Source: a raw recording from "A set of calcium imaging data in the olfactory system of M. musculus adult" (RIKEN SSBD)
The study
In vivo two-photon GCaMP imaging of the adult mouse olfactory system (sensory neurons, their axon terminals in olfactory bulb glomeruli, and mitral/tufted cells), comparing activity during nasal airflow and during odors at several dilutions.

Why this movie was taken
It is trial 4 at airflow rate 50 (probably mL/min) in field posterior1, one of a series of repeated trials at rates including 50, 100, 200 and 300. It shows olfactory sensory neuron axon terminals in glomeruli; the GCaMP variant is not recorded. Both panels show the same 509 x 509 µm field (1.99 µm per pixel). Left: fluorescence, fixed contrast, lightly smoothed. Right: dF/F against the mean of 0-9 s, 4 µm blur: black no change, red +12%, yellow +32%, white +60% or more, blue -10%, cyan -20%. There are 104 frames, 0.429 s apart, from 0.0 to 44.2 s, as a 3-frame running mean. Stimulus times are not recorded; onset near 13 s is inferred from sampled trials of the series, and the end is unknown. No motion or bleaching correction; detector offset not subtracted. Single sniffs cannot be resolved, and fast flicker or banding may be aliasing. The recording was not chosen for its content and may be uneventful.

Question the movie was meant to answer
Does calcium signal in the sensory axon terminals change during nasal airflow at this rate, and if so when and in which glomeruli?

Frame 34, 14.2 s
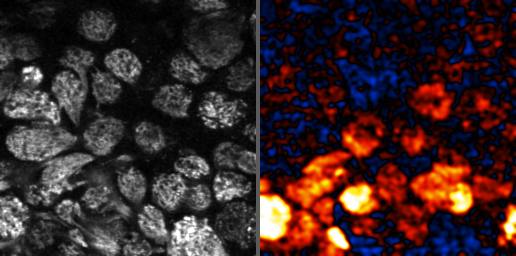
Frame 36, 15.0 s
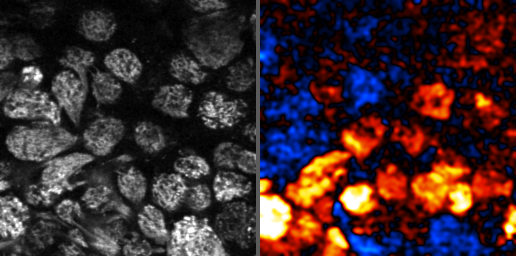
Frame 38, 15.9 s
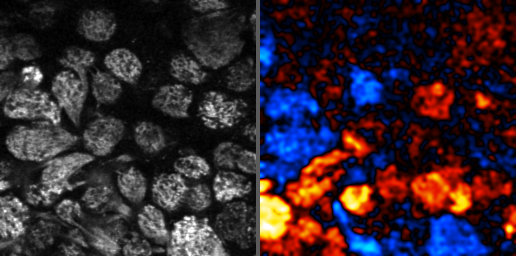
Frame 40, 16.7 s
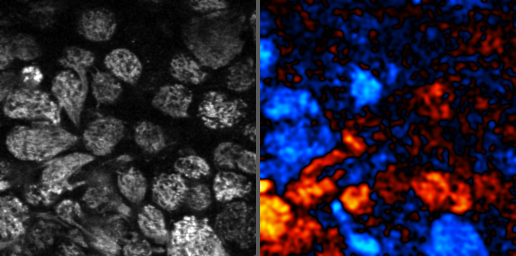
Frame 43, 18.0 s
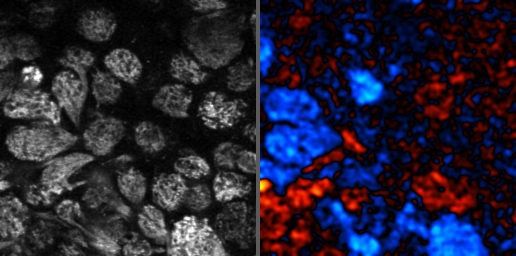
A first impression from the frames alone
An incoming axon bundle and its looped head lose calcium together beside strongly excited terminals. A thin dip appears along the bundle by 14.2-15.0 s, possibly as early as or earlier than the glomerular dips, and reaches about 16%. By 21.0-22.3 s the remaining dip forms an arch that matches the small loop at the head of the streak in the fluorescence panel, and traces of it last to about 33.9 s. Presynaptic inhibition acts at terminals, so a dip in the axon shaft points to fewer spikes leaving the nose. If the loop is the small target of these axons, a whole receptor-specific path may be reduced. That assignment is a guess. A narrow streak is also the structure most sensitive to slight displacement.

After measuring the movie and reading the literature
Neighbouring smell-nerve structures respond oppositely to nasal airflow
In six of six recordings of one field in a mouse's smell centre, a small knob of smell-nerve fibres lost calcium signal just as airflow began while the loop beside it gained signal, so the two do not act as one dimming pathway as first proposed.

Three tests that the larger claim needs could not be run: tracing the fibres in depth, imaging a calcium-insensitive channel, and blocking inhibition or recording the cells in the nose. What follows concerns one field, presumably in one animal.

A dip is present beside the excited glomerulus, but the loop does not share it at onset. In the main movie the knob at the right of the loop falls by 22%, the strand below it by 17% and the bright patch by 20% in frames 39-44, against baseline variation of 2-4%. As airflow begins the knob darkens while the loop, a few pixels away, brightens. With a baseline just before onset this holds in 6 of 6 movies, each beyond its own pre-stimulus range. With the displayed 0-9 s baseline it holds in 5 of 6, since trial 3 drifts downward first. At rate 50 the loop later falls below baseline in 4 of 4 trials, and the arch seen at 21-22 s is that fall added to the knob's remaining dip.

Could the processing have made this? Shifts are at most 0.28 pixel, worth at most 2.5% at the knob. Simulated blur darkens knob, loop and patch together and cannot brighten the loop. Detector undershoot does not fit, because the rate-50 dips deepen after the bright signals on the same lines have faded. The running mean blurs timing and removes any claim that the bundle leads: strand, knob and patch start at frames 34-35 and dipping glomeruli at 34-36. A true change of plane cannot be excluded from one plane, and defocus could add to the late shared fall.

Some measurements go against a single dipping shaft. In 300_2 the thin streak is excited at its loop end, flat in the middle and reduced at the patch end. In 100_1 it does not exceed noise. Nearby dark tissue also dips, so out-of-focus light matters there. The knob tracks a separate glomerulus (0.80) nearly as well as the patch (0.82), so a shared time course does not prove connection.

I infer neighbouring sensory axon groups with opposite calcium changes during airflow. Whether the fall reflects fewer spikes from the nose or inhibition in the bulb is untested.

The record has no paper text and the probable source, Iwata et al. 2017, was not found in the open collection. The nearest paper I opened, PMC13116878, already describes an airflow-dependent glomerular baseline with room to decrease. What is left as new is the opposite sign in two adjacent axonal structures.

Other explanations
1. First reader's version, one reduced path ending in the loop: about 4%. For: the late arch covers loop and knob. Against: opposite signs at onset in 6 of 6 movies.
2. Lateral displacement: about 1%. Shifts of at most 0.10 px (main) or 0.28 px (any movie) give at most 2.5% at the knob; even 1 px gives at most 10%.
3. Axial shift or defocus: about 5% for the onset contrast. Simulated blur lowers knob, loop and patch together and so cannot make the loop rise. It remains possible for part of the late fall shared by all three; a true change of plane cannot be simulated from one plane.
4. Detector undershoot after bright pixels on the same scan lines: about 2%. The knob and patch dips are deeper in frames 39-44 than in 34-36 in all rate-50 trials although the left-row signal has fallen 3-6 fold.
5. Blood absorption: about 5%. Opposed neighbours and a dip following the structure outline argue against; no inert channel.
6. Out-of-focus light: contributes. Dark tissue NE of the streak dips 6-17% in the 50 trials. For knob and patch the within-region slopes stay negative. For the thin streak it is live: middle-third ridge contrast in frames 39-44 is within one null SD in 50_4 and 50_2, +2 SD in 50_1, negative in 50_3, 100_1 and 300_2, the last contaminated by a bright flank.
7. Bleaching or drift: about 2%. Detrending keeps the onset signs in 6 of 6 movies.
8. Presynaptic GABA-B/D2 inhibition against fewer nasal spikes: not separable here.

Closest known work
Nearest opened: PMC13116878 (passages). Basal glomerular calcium depends on OSN spiking and nasal airflow, and its heterogeneity allows graded decreases; it cites Iwata 2017 among papers finding airflow responses in about 50% of glomeruli. Same: an airflow-sensitive baseline that can fall. Left as new: opposite changes in two adjacent axonal structures at flow onset, in one field.
PMC7335155 (opened by passages): OSN terminals with GCaMP3; inhibitory responses are easier to detect in glomeruli than in OSN somata, and GABA-B/D2 suppression is discussed. Differs: odors, no axon strands.
PMC11021479 (opened by passages): suppressed boutons, but of cortical feedback axons.
PMC8270923 (not opened, listing): differing presynaptic activity within single glomeruli of Xenopus larvae.
Inagaki et al. 2020 on widespread inhibition in mouse OSNs: cited in PMC7335155, not opened.

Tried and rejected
Displacement: rejected by registration and simulation. Saturation: negligible. Blur as the cause of opposite signs: rejected. Scan-line undershoot: rejected. Drift: detrended, onset signs kept. Joint bundle and loop dip at onset: rejected. Bundle leading glomeruli: not resolved. Joining knob to patch by correlation: not specific. Uniform dipping shaft: not supported. The last literature query was refused, no searches left.

